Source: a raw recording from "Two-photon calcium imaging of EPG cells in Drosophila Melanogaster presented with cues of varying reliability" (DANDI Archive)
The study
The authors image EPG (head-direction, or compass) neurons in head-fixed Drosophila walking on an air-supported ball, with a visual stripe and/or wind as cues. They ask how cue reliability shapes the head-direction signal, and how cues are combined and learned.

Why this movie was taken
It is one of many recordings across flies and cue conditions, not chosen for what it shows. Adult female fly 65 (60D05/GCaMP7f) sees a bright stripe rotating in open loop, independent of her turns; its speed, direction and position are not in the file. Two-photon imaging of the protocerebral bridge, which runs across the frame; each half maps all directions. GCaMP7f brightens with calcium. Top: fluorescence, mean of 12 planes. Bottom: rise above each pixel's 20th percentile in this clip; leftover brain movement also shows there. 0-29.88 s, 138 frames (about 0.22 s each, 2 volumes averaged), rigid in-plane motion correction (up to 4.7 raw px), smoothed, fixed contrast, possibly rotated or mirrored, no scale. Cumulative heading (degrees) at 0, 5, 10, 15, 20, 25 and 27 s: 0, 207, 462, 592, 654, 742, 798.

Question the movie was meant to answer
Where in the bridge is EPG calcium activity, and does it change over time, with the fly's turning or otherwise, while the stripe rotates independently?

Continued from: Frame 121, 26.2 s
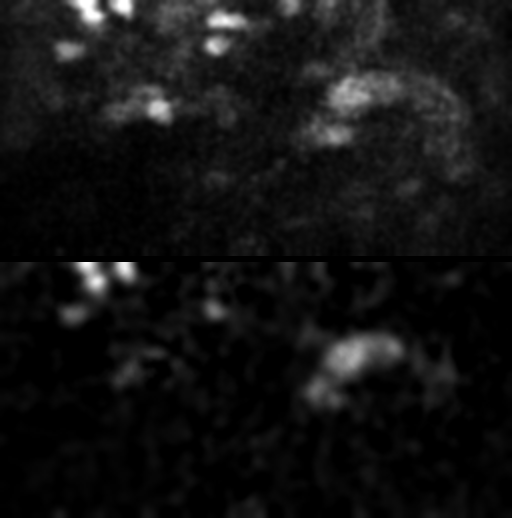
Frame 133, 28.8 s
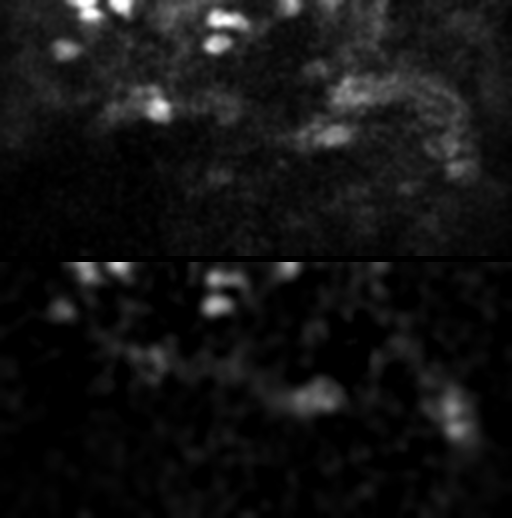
The EPG bump continues medially past the arch, then appears to wrap to the lateral end of this half of the bridge. The GCaMP7f rise tips from the medial arch to the medial site through 27.0 s, and by 27.5 s the medial site clearly dominates. The lateral limb is only faintly raised at 28.4 s but bright by 28.8 s, while the medial site stays active and the medial arch is at baseline. A faint, patchy arch signal at 28.4 s is too weak to show a bump travelling back across. The order repeats that of 2.0 to 5.7 s, strengthening the idea that these ends represent neighbouring directions and that both sites now carry one bump straddling the join.

Her turning quickens to 44 degrees in the second from 26 s, supplying about 37 degrees by 27.0 s, which matches the shift of the centre of activity over that stretch. Self-motion alone could explain this first handover. No later heading is given, so the wrap cannot be assigned to turning or stripe.

The opposite half stays weak, with a brief rise near its spot at 27.9 s, so it cannot confirm the wrap. Somata also exchange brightness, from their own calcium or slight depth movement.

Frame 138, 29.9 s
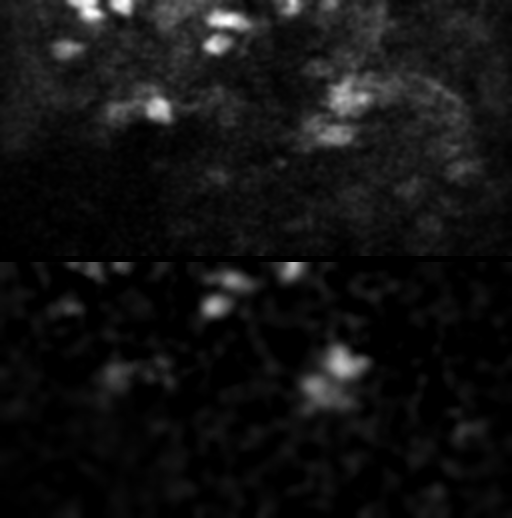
The EPG bump turns back across the join between the two ends of this half of the bridge, without ever having moved along the arch. The medial site and lateral limb share the GCaMP7f rise until 29.2 s. The limb then fades, leaving the medial site dominant at 29.4 s; the medial end of the arch joins by 29.7 s and is the stronger of the two by 29.9 s. The middle of the arch stays dark, so this repeats the 5.9 to 6.5 s reversal and strengthens the wrap reading. Inhibition is probably silencing the limb's cells as excitation recruits those on the other flank, with calcium decay slowing the visible fade.

In the opposite half, a weak patch returns lateral to the bright spot at 29.9 s, the partner expected for medial arch activity, though faint. Somata barely shift, so movement is an unlikely cause. No heading is given after 27 s, so a counter-turn and the stripe's pull cannot be separated.

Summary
EPG neurons hold a heading estimate as a bump of calcium, which the wiring copies into both halves of the bridge (PMC5440168, PMC10881393). Recurrent excitation and inhibition are thought to sustain it, while self-motion and visual inputs move it.

The first frame is a start-of-scan effect, shared with another recording of this fly. In the better-resolved half, the bump then moves from the arch to the medial site by 2.0 s, by about as much as she turns, and stays near there until 5.2 s. It appears at the lateral end at 5.7 s and returns medially by 6.5 s, probably wrapping between ends that represent neighbouring directions. It smears at 8.3 s and reforms by 9.2 s.

From then until about 26 s it shuttles between the medial arch and lateral limb, with the opposite half usually moving the matching way. Lateral positions come near 9.5, 13.3, 17.5, 20.3 and 25.4 s. The longest holds in this stretch are medial, about 14.8-16.4 s and 21.8-23.8 s. By 28.8 s the bump again straddles the probable join, and by 29.9 s it is back at the medial end.

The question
Partly answered. Activity lies mainly in one arch-shaped half of the bridge, from medial site to lateral limb, with a weaker counterpart in the other half. It clearly moves: compare 14.2 s (broad arch), 21.8 s (medial arch) and 29.9 s (medial arch and site). The two halves are tightly paired: the opposite midline segment follows the lateral arch and limb (r = 0.96), and the opposite lateral patch follows the medial arch (r = 0.75). Brain movement would hardly do this.

The bump does not simply follow cumulative turning. Heading advances about 800 degrees by 27 s, over two turns, yet no complete bump rotation was seen. Turning still seems to matter: from 9 to 27 s, seconds with more forward turning have more medial movement (r about -0.67, 18 seconds), while lateral swings come mostly when she turns little, as at 12-13 s (2 degrees). That fits self-motion pushing one way and something else, perhaps the stripe, pulling the other. It fails at 6-7 s, when she turns 92 degrees while the bump moves back. The stripe's part cannot be decided without its position.

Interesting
1. The bump repeatedly shuttles over part of the ring, reaching lateral positions every 3-5 s. In recordings from two other flies with a rotating stripe, the bump instead cycles every 1.9 s, even while one hardly turns; neither this recording nor another from this fly shows that rhythm. Her compass may be less captured by the stripe, or the stripe may move differently. I am confident of the shuttling and the contrast, not the cause. Regressing bump velocity on finely sampled yaw and stripe velocity, then repeating in darkness, would test this.

2. Somata brighten in slow groups that do not clearly track bump position. One soma above the opposite half brightens by about 40% between 9 and 16 s and falls back after 24 s, alongside the spot below it, while the bump swings both ways. Slow depth drift or a change in overall drive is likelier than directional tuning. Confidence is moderate; a calcium-insensitive reference would separate them.

3. Bump strength changes slowly: low until 8 s, two to three times higher from 9 to 20 s, low again by 27 s, and the profile is broad at 14.2 s but narrower at 21.8 s. This could reflect cue conflict or walking state, but its time course resembles the soma brightening, so depth drift could contribute. Comparing bump strength with walking speed and stripe-heading mismatch, again with a reference dye, would test this.

